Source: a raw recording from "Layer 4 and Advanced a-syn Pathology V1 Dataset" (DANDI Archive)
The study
Mice received alpha-synuclein preformed fibrils, which seed Lewy-like aggregates, in primary visual cortex (V1). Neuronal calcium was then imaged there in vivo, in layer 4 at 3-6 months and, in Thy1-jRGECO1a mice such as this one, at an advanced stage (11-13 months).

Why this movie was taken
It is one of many recordings, a spontaneous activity run in live mouse 1165, 11 months after injection; whether it got fibrils or was a control is not stated. Two-photon imaging of jRGECO1a, a red calcium indicator in excitatory neurons that brightens when they fire; it does not label aggregates. Left: fluorescence, fixed contrast. Right: same field, dF/F against each pixel's 30th percentile in the clip, black 0% to white +60%; fine speckle is noise and embossed edges are tissue motion. The clip covers 59.6 s in 150 frames (about 0.4 s apart), from raw frames 2351-2950 of 3000 taken at 10 Hz, 4 averaged per frame, so fast events are blurred. Frames were rigidly aligned (shifts up to 8 px) and smoothed in space and time; bleaching was not corrected. Scale not recorded; the excerpt was not chosen for its content and may be uneventful.

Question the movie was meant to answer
What calcium activity, if any, occurs in this field during a spontaneous run, where and when, and what is only motion or noise?

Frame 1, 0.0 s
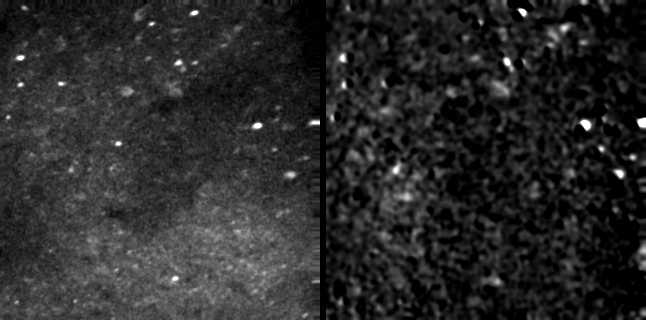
This is the visual cortex of a live, ageing mouse, where excitatory neurons carrying jRGECO1a receive input from thalamus and from each other and fire even without a stimulus. Each spike burst opens voltage-gated calcium channels; calcium binds the indicator and brightens the cell within a fraction of a second, and once firing stops the signal fades quickly, with a half-decay of 0.11-0.18 s reported in Thy1-jRGECO1a lines (PMC6181368). Dendrites and axons between the cell bodies carry the same sensor, giving the hazy neuropil glow. The run asks how much of this spontaneous firing occurs at an advanced stage, since alpha-synuclein aggregates could disturb excitability or synapses, though this animal's treatment is unknown.

At the start the network looks mostly quiet. A few faint, soma-like bodies stand out from dim neuropil in the upper half, and the more central one is modestly raised in dF/F, possibly a neuron with elevated calcium. A small spot and a weaker patch in the left-centre neuropil are also raised, perhaps from a process or local activity. The compact, very bright grains are probably indicator trapped in lysosomes, which jRGECO1a is known to do (PMC4846379), or lipofuscin; their paired bright and dark dF/F edges indicate displacement, not firing. The dark central band is probably vessel shadow. One frame cannot establish transients.

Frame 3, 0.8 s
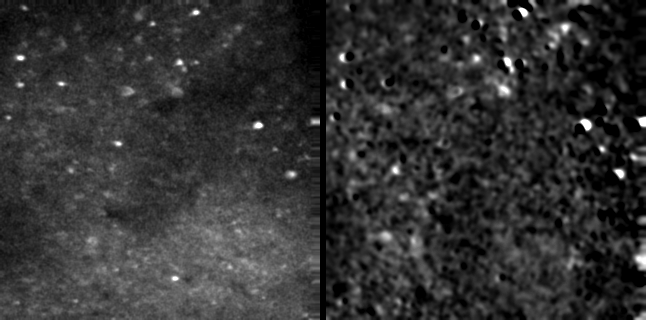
The network stays mostly quiet, with no synchronous burst across cell bodies. The best candidate for activity is a faint, soma-sized body in the lower-left neuropil: it was barely distinguishable at first, rises in dF/F by 0.4 s and is clearer in fluorescence now. Calcium entering during a few spikes could do this, but the bright grains shift at the same time and gain dark flanks, and the vessel-like shadow changes shape. Brain movement, including a change in depth that rigid alignment cannot undo, could equally have brought this cell into focus.

The upper central neuron remains raised, but its signal is now concentrated toward one side, which weakens the case for elevated calcium and favours displacement. The left-centre patch fades, while the small spot beside it persists. The neuropil's slight, diffuse lift could be weak shared synaptic activity, though motion or uneven noise explains it as well. A rise and decay while the grains hold still would separate firing from motion.

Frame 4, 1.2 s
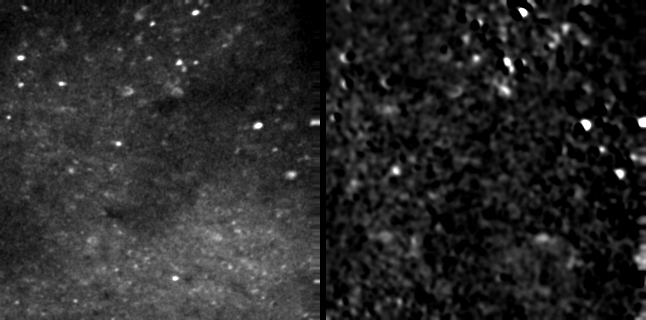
The neurons still show no shared burst, and the neuropil's slight lift from the last note has reversed: dF/F falls across most of the field within 0.4 s. Weak synaptic activity could subside that fast, but a small change in focal depth or overall brightness fits equally well, so I would not count the lift as a network event.

The lower-left soma-sized body dims along with its surroundings. Calcium clearance would produce that, but a fall shared with the background is weak evidence for a transient.

A better candidate appears in the bright neuropil right of centre in the lower half, where a small, soma-sized patch brightens in both fluorescence and dF/F while most tissue dims. It lacks a strong dark flank, so a neuron or thick dendrite may be taking up calcium during a few spikes. The persistent left-centre spot is unchanged and overlies a small grain, which favours displacement over the local activity suggested at first.

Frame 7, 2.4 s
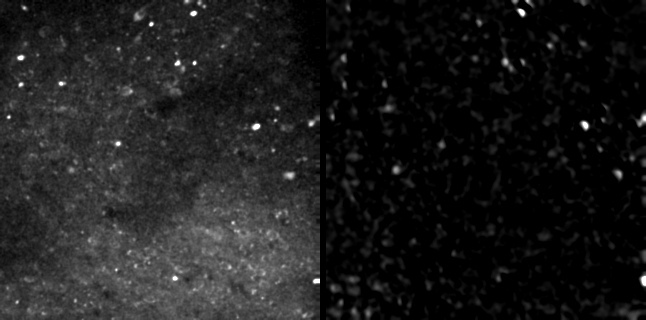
The network settles to near-baseline, and one small region behaves as a brief calcium transient would. The soma-sized patch in the lower-half neuropil right of centre peaks at about 1.6 s while its surroundings dim, weakens by 2.0 s and is lost by 2.4 s. A short spike burst in a neuron or thick dendrite, followed by calcium extrusion and buffering, would give that time course, making this the best activity candidate so far.

It is still not secure, because the tissue is resettling at the same time: fine puncta in the neuropil sharpen, and grains on the right shift slightly while those on the left hold still, a distortion rigid alignment cannot correct. The upper central neuron and the lower-left body lose their dF/F signal during this settling, so their earlier brightness, like the diffuse neuropil lift, was probably mostly displacement or focus change. The left-centre spot only fades gradually, with no spike-like onset.

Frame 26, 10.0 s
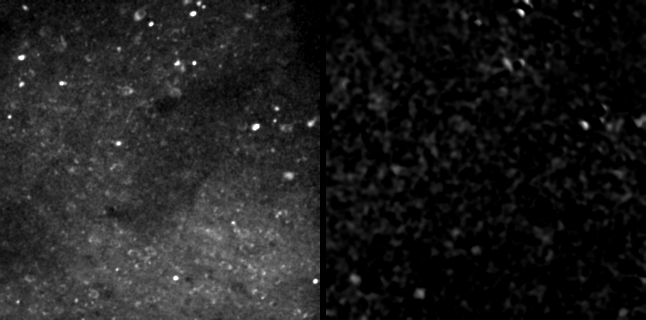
The neurons fire sparsely, as brief signals in single cell bodies. The clearest is a ring-like soma near the lower edge, left of centre: it rises from background at 2.8 s to a peak at 4.0 s and is lost by 5.2 s, brightening by roughly half in fluorescence while the puncta around it do not change. A short spike burst explains that. Two neighbouring bodies near the lower-left margin then brighten together at 7.6-8.0 s and are largely gone by 8.8 s, while others to the right peak at 8.4-9.2 s. By 9.6-10.0 s a lower-left body is raised, and the lower-edge soma rises again, more weakly. Several of these match ring-like profiles, as expected of somata whose nuclei exclude the indicator.

The neuropil also lifts, peaking near 8.0 s, and subsides by 10.0 s. Because puncta and rings in the lower neuropil stay as sharp as before, summed calcium in axons and dendrites is the likelier source than a change in focus.

Motion explains other changes: the lower-right edge grain loses its dF/F signal, while a ring-like soma beside the right-hand grains comes into view by 4.8 s and stays, probably a shift in depth.

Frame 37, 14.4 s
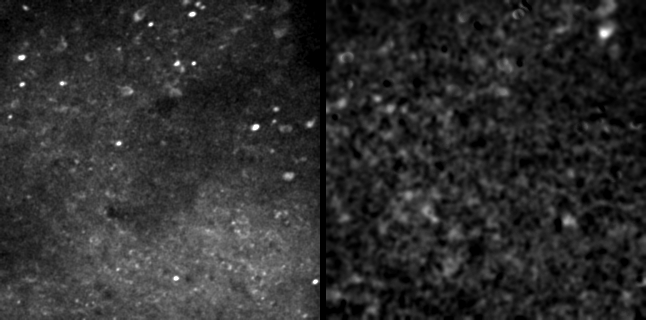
Neurons in the lower neuropil keep firing sparsely, and the interval ends with a field-wide rise that is mostly neuropil calcium. The best single-cell candidate is a small, soma-sized patch near the lower edge, centrally placed: it is near background at 11.2 s, peaks at 12.4 s and is gone by 13.6 s. Because it stays in one place while nearby grains hold still, a short spike burst followed by clearance is plausible. A left-hand spot instead builds more gradually to 12.8 s, then fades. A ring-like soma in the lower-right corner also brightens at 13.2-13.6 s, when the field is quiet.

By 14.4 s dF/F lifts almost everywhere. Rings and puncta soften slightly as it starts, so the brain probably moves a little, but the grains do not dim and the pattern of fine structure stays nearly the same, which a change in depth large enough to brighten the whole field should have altered. Many axons and dendrites taking up calcium together fits better. A soma near the upper right edge roughly doubles its fluorescence with this lift, as a cell driven by the same input would.

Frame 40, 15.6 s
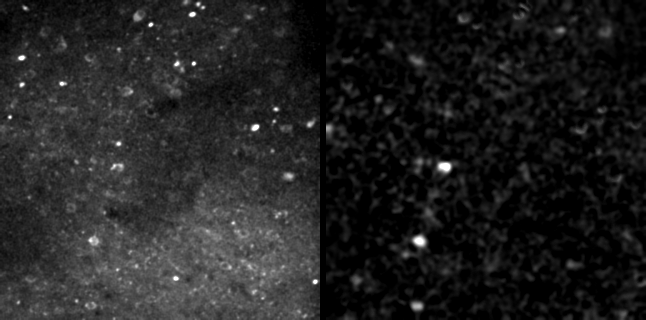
Three neurons in the left half of the field follow the field-wide lift with near-simultaneous firing. One soma beside a left-centre grain and a ring-like soma further down start rising at 14.8 s, are near their peaks at 15.2 s, up by 70-80% in fluorescence, and hold there at 15.6 s even as the surrounding neuropil falls. Calcium influx during spike bursts would produce this steep, cell-confined rise, and the nearby grains barely move. A third, ring-like soma near the lower edge rises more weakly with them, by about 40%. All three peak within one 0.4 s sample of each other and about a second after the neuropil crest, so shared input is likely, although this sampling cannot establish spike synchrony.

The field-wide lift is mostly gone by 15.6 s while rings and puncta remain in place, as expected when activity in axons and dendrites subsides. The soma near the upper right edge peaks at 14.8 s and fades over about a second, and a neighbouring body peaks at 15.2 s and falls by 16.0 s. Both decays fit calcium clearance, perhaps with a few late spikes.

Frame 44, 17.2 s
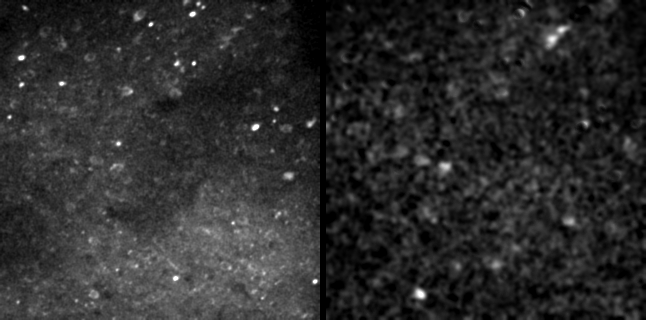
The left-half neurons complete their calcium transients, and a second wave of activity follows. The left-centre soma falls steadily from 15.6 to 16.4 s, while the ring-like soma below it loses about half its signal by 16.0 s and most of it by 16.4 s. Thy1-jRGECO1a signals are reported to halve in under 0.2 s once firing stops (PMC6181368), so clearance alone can account for the fast loss, and the slower cell probably kept spiking.

At the lower edge, the third ring fades as a second ring just above it fires: this soma starts at 16.0 s, doubles its fluorescence by 16.8 s and is weaker by 17.2 s. Both outlines keep their own places and the puncta around them do not change, so these are two adjacent neurons active in turn. The upper ring is the one that brightened at 4.0 s.

By 17.2 s the neuropil lifts broadly again with grain brightness unchanged, the left-centre soma climbs for a second time, and an elongated pair of bodies at upper right brightens. Shared synaptic and axonal activity is the likelier reading. A straight, thin process in the lower half may be a dendrite or axon filling with calcium.

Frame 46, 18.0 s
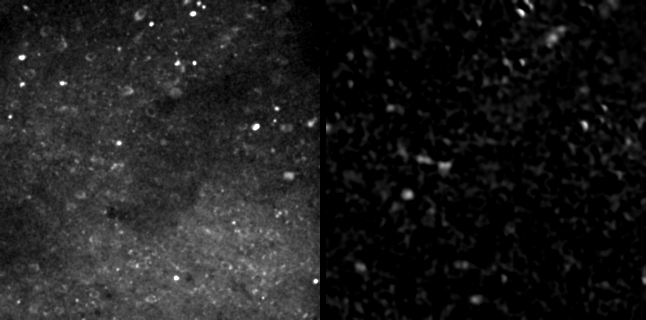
The second wave subsides, and cells drop out of it at slightly different times. The upper-right pair gives a good case for firing: it is strongest at 17.2-17.6 s, staying bright while the surrounding neuropil falls, then fades at 18.0 s. The left-centre soma likewise peaks at 17.6 s, after the neuropil crest, and is weaker at 18.0 s. A short burst followed by calcium clearance fits both. The left-centre soma's flattened outline and a dark gap beside its neighbour suggest a little displacement as well.

The neuropil lift collapses within 0.8 s and the thin process disappears with it. Grains hold their brightness and the fine structure keeps the same pattern, so synaptic and axonal activity ending is a simpler cause than a change in depth. The upper of the two lower-edge rings loses most of its signal by 17.6 s and is at background by 18.0 s, a decay fast enough for this indicator once firing stops.

At 18.0 s a compact left-side soma and two weaker lower bodies emerge against the dark background. They may be firing between population events, but their decay is needed to decide.

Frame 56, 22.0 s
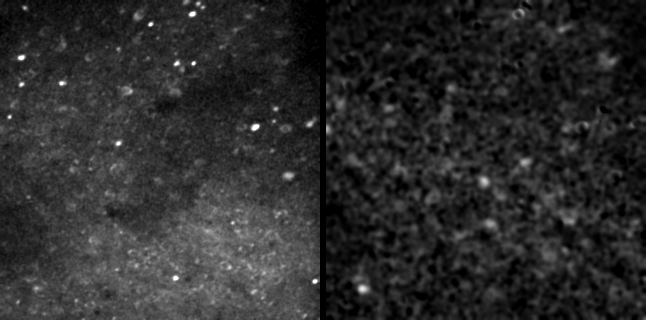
The left-centre neuron gives this interval's clearest firing. It is near background at 18.8 s, begins to rise as a neuropil lift builds at 19.2-19.6 s, peaks at 20.0 s about 70% above baseline, just after that lift has passed its crest, weakens through 20.8 and 21.2 s and is nearly lost by 21.6 s. The fall takes over a second, longer than the indicator needs after a single burst, so a few further spikes are likely. It is the same soma that brightened at 15.2-15.6 and 17.6 s, so this neuron fires repeatedly, each time within about a second after a neuropil crest.

Of the bodies left undecided at 18.0 s, the compact left soma mostly fades by 18.8 s. A central lower soma instead strengthens to 18.8 s, persists at 19.2 s and is gone by 20.0 s, again transient-like.

At 22.0 s neuropil dF/F lifts broadly once more. Rings and puncta soften slightly, but grain brightness does not change, so neuropil calcium is the likelier source. A central spot brightens with both lifts, at 19.2-19.6 and 22.0 s, as a cell or process coupled to the population would; a lower-left body is brighter, but its decay must be seen.

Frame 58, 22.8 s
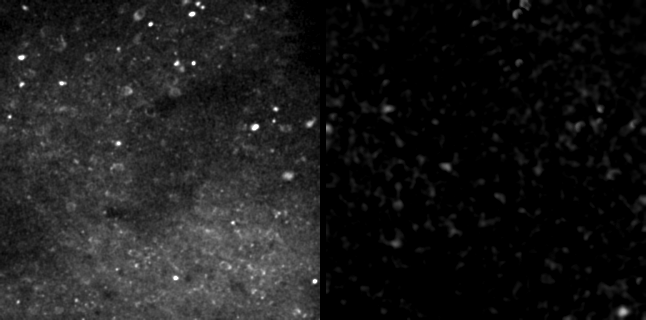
The population activity of 22.0 s switches off: the neuropil lift collapses in two steps and is nearly gone by 22.8 s. Rings beside the vessel-like shadow and in the lower neuropil look crisper against the darker background, but the grains keep their brightness, so calcium clearing from axons and dendrites is a better explanation than a return to another depth. Slight movement may add to the softening and recovery.

The lower-left body falls by more than a third by 22.4 s and is at background by 22.8 s. The central spot fades along the same course. Both decays fit this fast indicator after a short burst, and both bodies rose and fell with the neuropil, as neurons recruited by the same input would; their coupling to the lift also means some surrounding neuropil signal is mixed in.

A soma near the lower-right corner does the opposite. It is inconspicuous at 22.0 s, begins to rise at 22.4 s and is clearly bright at 22.8 s against falling neuropil, while the puncta and the small body beside it stay the same. A spike burst outside the population event would explain this. A small spot left of centre also appears at 22.4 s and outlasts the collapse, though weakly.

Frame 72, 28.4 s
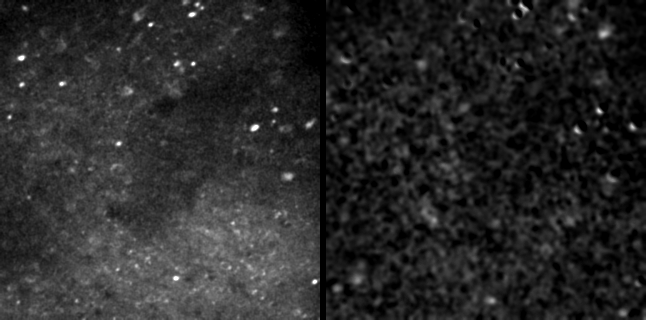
Several neurons fire here at different times, some with the neuropil and some between its lifts. The best candidate is a soma at lower right, with a neighbour beside it: it rises from 25.2 s, is bright at 26.0-26.4 s, falls by 26.8 s and is near background by 27.6 s, while the puncta around it hold still. A soma at upper left brightens by 26.4 s and stays moderately raised at 28.0 s after the neuropil has fallen, which suggests continued spiking. A compact body left of centre is raised from 25.2 to 27.6 s, but it is smaller than the somata and swells slowly, so it may be a process or a grain shifting slightly rather than a firing cell.

The lower-right corner soma completes a transient, peaking at 23.2 s about 60% above baseline and fading by 24.4 s, and fires again at 27.6 s. Its neighbours do not change with it, so spiking in the quiet gaps between neuropil lifts is likelier than a cell crossing the focal plane. Conversely, a soma near the upper right edge brightens with the lift that starts at 28.4 s, as at 14.4 s. It seems to follow the population, although some softening of outlines at 28.4 s shows that movement contributes.

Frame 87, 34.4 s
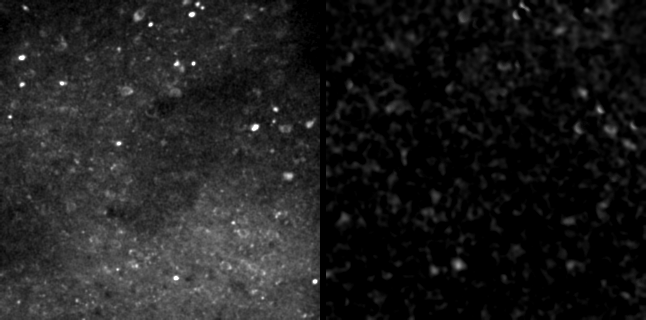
A strong neuropil lift is followed by a run of single-cell events. The lift crests at 28.8-29.2 s. Here the grains dim by about 6% and fine detail softens, so a depth shift contributes more than in the earlier lifts, though neuropil calcium probably rises too. The upper-right edge soma nearly doubles with it and is back near baseline by 30.4 s.

The strongest later signal comes from the upper of the two ring-like somata at the lower edge. It is inconspicuous at 30.4 s, bright at 31.2-31.6 s and gone by 32.4 s, as a short spike burst followed by clearance would produce. The left-centre neuron fires again at 32.0 s, with another neuropil lift. A soma near the upper right stays raised from 29.6 to 31.6 s, while the neuropil falls and partly recovers, so focus alone explains it poorly.

A lower-left body peaks at 33.6 s and is weak by 34.4 s, while a neighbour peaks at 34.0 s and fades more slowly. They overlap at 34.0 s, which favours two cells firing slightly apart over an exchange between planes. The ring-like soma beside the right-hand grains is raised from 31.2 s onward, but those grains show displacement edges, so firing there is unproven.

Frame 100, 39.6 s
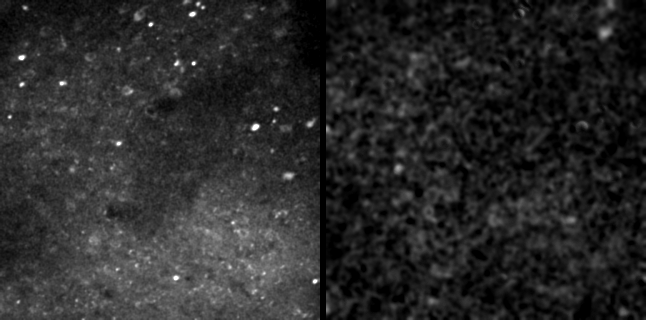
Neurons again load with calcium one at a time, while the neuropil lifts twice. The best candidate is a compact soma at upper left: it is at background at 35.6 s, peaks at 36.4 s against mostly dark neuropil, halves by 37.2 s and is gone by 38.0 s, so a spike burst followed by clearance fits well. A lower central body is raised at 36.4-37.6 s, but it lies beside a grain and overlaps a neuropil lift that crests at 37.2-37.6 s. The small left-centre body is also bright, from 35.6 to 38.0 s, as it was at 25.6-27.6 s; it rises over more than a second and is no larger than a grain, so it is weaker evidence for a firing soma. The lower-left neighbour from the last note fades by 35.6 s, a plausible calcium decay.

The lower-right corner soma fires in the quiet gap at 38.8 s and is fading as the neuropil lifts broadly again at 39.6 s, when the edge soma at upper right brightens by about half. Grains and fine structure are unchanged across this switch, which favours two cells with opposite timing relative to the population over a depth shift. The soma beside the right-hand grains loses its signal as their displacement edges fade, weakening the case that it fired.

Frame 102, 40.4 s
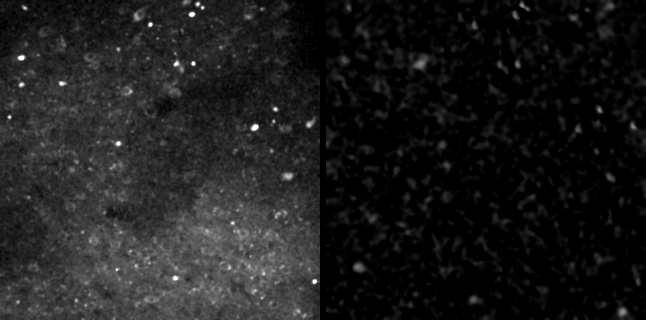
The population event of 39.6 s ends: the neuropil lift collapses in two steps and is almost gone by 40.4 s. Rings and puncta stand out more against the darker background, but grain brightness and the fine-structure pattern hold, so the loss is mostly calcium clearing from axons and dendrites. The upper-right edge soma stays bright at 40.0 s and is nearly lost by 40.4 s, again following the neuropil with a short delay. The lower-right corner soma starts to rise as the neuropil darkens, repeating its habit of firing between lifts. The small left-centre body fades with the neuropil, so its return at 39.6 s does not establish a burst.

The upper-left soma is a good activity candidate: it strengthens and becomes more compact at 40.0-40.4 s while its surroundings fall. Calcium entry during a few spikes could cause this, although some of the change may be contrast against darker neuropil. A lower-left soma begins at 40.0 s and is clear by 40.4 s, with a faint ring in fluorescence; its rise against falling neuropil also favours spiking, but its decay has not been seen. Small edge signals at several grains indicate displacement.

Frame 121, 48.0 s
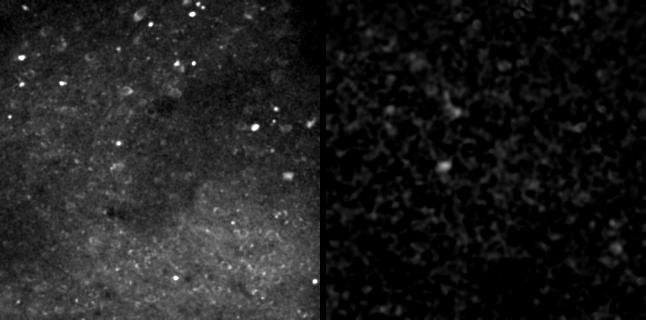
Activity is partly shared here. With the neuropil lift at 41.2-41.6 s, the left-centre soma, the upper-right edge soma and a soma in the right-hand neuropil brighten together and fade by 42.4 s. The lower-left soma from the last note peaks earlier, at 40.8 s, and is lost by 42.0 s, completing a plausible transient.

Around 44.0 s several well-separated bodies brighten within about 0.4 s of each other: a very bright lower-edge soma, one further left, one near the lower-left margin and one at the upper right, as the lower neuropil lifts. Grain brightness does not change, so common input is likelier than a new plane. A neighbour of the lower-edge soma peaks earlier, at 43.2 s, and is at background by 44.4 s. The small left-centre body is raised from 43.6 to 45.6 s, as at 25.6 and 37.2 s, but its slow swell and grain-like size keep it doubtful.

The lower-right corner soma fires again in dark neuropil at 46.8 s. By 47.6-48.0 s the left-centre soma rises with the next neuropil lift and outlasts it, which fits another spike burst, but its decay is needed.

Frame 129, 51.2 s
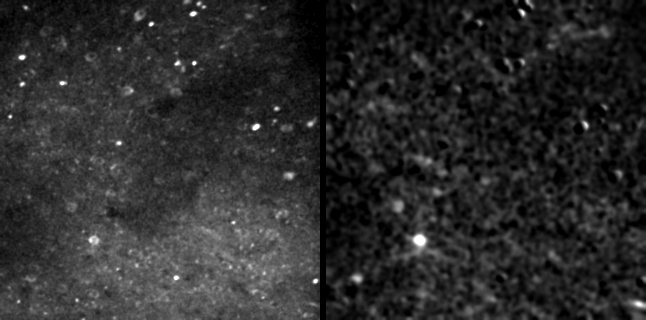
A lower-left neuron now gives one of the clip's clearest signs of firing. It is the ring-like soma that fired at 15.2 s: weakly raised at 50.8 s, it brightens by about 85% by 51.2 s and fills in brightly in fluorescence without moving. Thin lines seem to radiate from it, perhaps proximal dendrites, as expected if spikes load soma and dendrites with calcium. The neuropil lifts at the same time, so the cell probably joins a population event; upper grains gain displacement edges, but grain brightness holds and the fine detail around the cell is unchanged. Its decay is still needed.

The left-centre soma dims at 48.4-48.8 s, climbs with the neuropil lift of 49.2 s and peaks just after it at 49.6-50.0 s, when the neuropil is dark again. It falls by more than half at 50.4 s and is gone by 50.8 s, a fast decay that fits clearance after a burst. A smaller neighbour is raised only at 49.2-49.6 s.

The upper lower-edge ring peaks at 50.4 s and is fading by 51.2 s, while a body nearer the left margin peaks then. Somata are thus staggered by fractions of a second around the shared neuropil rises.

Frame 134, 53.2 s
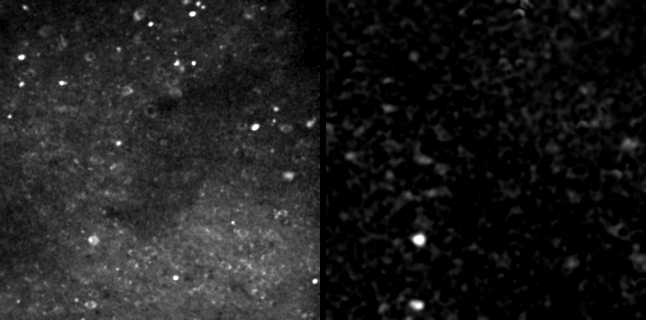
The lower-left neuron keeps its calcium high for at least 2 s, and it does so in more than one burst. Its dF/F looks constant at the display ceiling, but fluorescence shows two peaks, about 90% above baseline at 51.6 s and again at 52.8 s, with a dip to about 67% at 52.0 s. The two neuropil crests of this interval, at 51.2 and 52.4 s, each come just before a peak, so the cell probably fires with each population event. It is still about 75% up at 53.2 s, after the neuropil has collapsed, so a depth shift cannot be the main cause. The lines radiating from it mostly fade by 51.6 s; thin dendrites can clear calcium faster than somata, but they may have left focus, so the earlier dendrite reading stays tentative.

The lower of the two lower-edge rings rises from 51.6 s, peaks at 52.8 s about 80% above baseline and is still bright at 53.2 s. Outlasting the neuropil favours spiking. Its upper neighbour is at background throughout its peak.

Two left-centre bodies brighten at 52.4-52.8 s and fade with the neuropil, as do the upper-right patches. Grains and fine structure away from these cells hold, so a shared, brief activation ending is likelier than refocusing.

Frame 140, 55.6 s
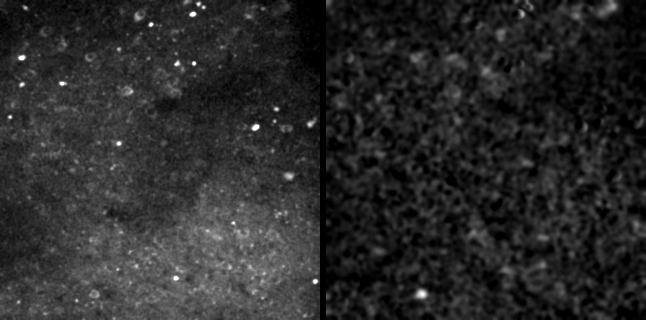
The lower-left neuron stops its sustained firing and clears its calcium. Its soma dims stepwise from 53.6 s, is weak by 54.0 s and nearly gone by 54.4 s, while its ring stays in place in fluorescence. This is the decay its rise still needed, so firing is now the best reading.

A second neuron, in the lower-right neuropil, gives an equally clean transient. Its soma is only a trace at 53.6 s, jumps to the top of the range at 54.0-54.4 s, weakens at 54.8 s and is lost by 55.2-55.6 s. It falls as the neuropil rises, which neither focus nor shared input explains well, and it lies where the lower-right soma fired at 26.0-26.4 s, so this is a repeat.

The lower of the two lower-edge rings loses most of its signal within 0.4 s, as this fast indicator allows, and the ring just above it strengthens from 54.0 to 55.6 s. Both outlines stay where they were and the puncta between them do not change, so two adjacent neurons are firing in turn, as near 16 s.

By 55.6 s the neuropil lifts broadly and the upper-right edge region brightens slightly. Grain brightness holds, so another round of shared axonal and synaptic activity is the likelier cause.

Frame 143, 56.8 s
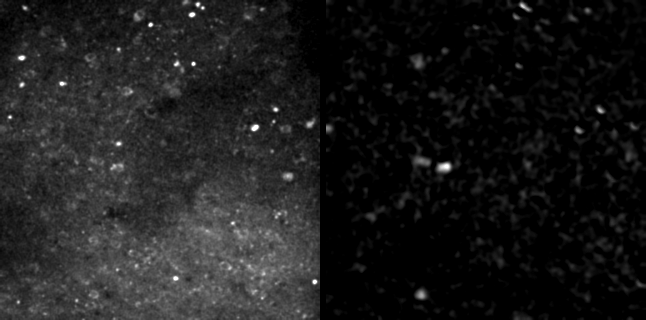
The left-centre neuron fires again. Its soma starts to rise at 56.0 s, at the crest of the neuropil lift, reaches the top of the dF/F range by 56.4 s and holds there at 56.8 s while the neuropil collapses around it. It brightens in fluorescence by nearly 60%, and the grain just above it barely moves, so calcium entry during a spike burst fits. A peak just after a neuropil crest is the pattern this cell also showed at 20.0 and 49.6 s. A flattened neighbour rises more weakly at the same moment; shared input is likely, but neither cell's decay has been seen.

The upper lower-edge ring dims only gradually and outlasts the neuropil's fall, which fits continued firing in that cell.

The neuropil drops within 0.8 s from a strong lift to near its lowest level. Grains on the right gain displacement edges, so there is some movement, but fine structure keeps its pattern and contrast, so the collapse is mostly the end of shared activity in axons and dendrites. An upper-left soma peaks at 56.4 s and is still raised at 56.8 s, perhaps weakly active.

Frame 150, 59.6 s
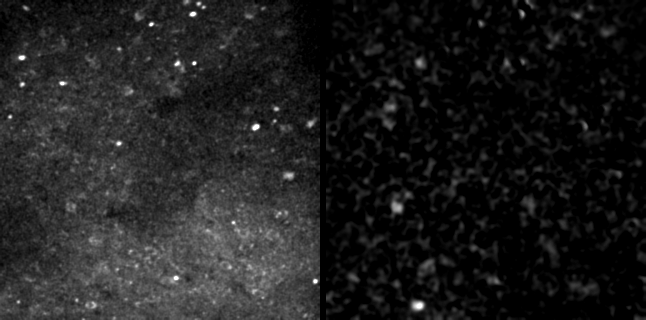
The left-centre neuron ends its calcium signal: its soma halves by 57.2 s and is lost by 57.6 s, a decay well within this indicator's speed. Its flattened neighbour and the neuropil fall with it, and the neuropil reaches its lowest level of the clip at 57.2-57.6 s. Because grains keep their brightness and fine structure its pattern, this looks like a quiet spell in the population rather than a loss of focus.

The upper lower-edge ring also clears by 57.6 s. Its lower neighbour then starts at 58.0 s, reaches the top of the dF/F range by 58.4-58.8 s and stays bright through 59.6 s, although the neuropil remains low. The upper ring stays at background meanwhile and neither outline shifts, so these are two separate neurons. The lower one is probably spiking repeatedly, though its decay is unseen.

A lower-left soma brightens at 59.6 s, and the upper-left soma returns, with the neuropil only slightly raised; one final, noisier frame cannot show whether they fire. Overall, the clip supports sparse somatic firing set against recurring, field-wide neuropil activity, with motion dominant only at the start and mixed into a few lifts.

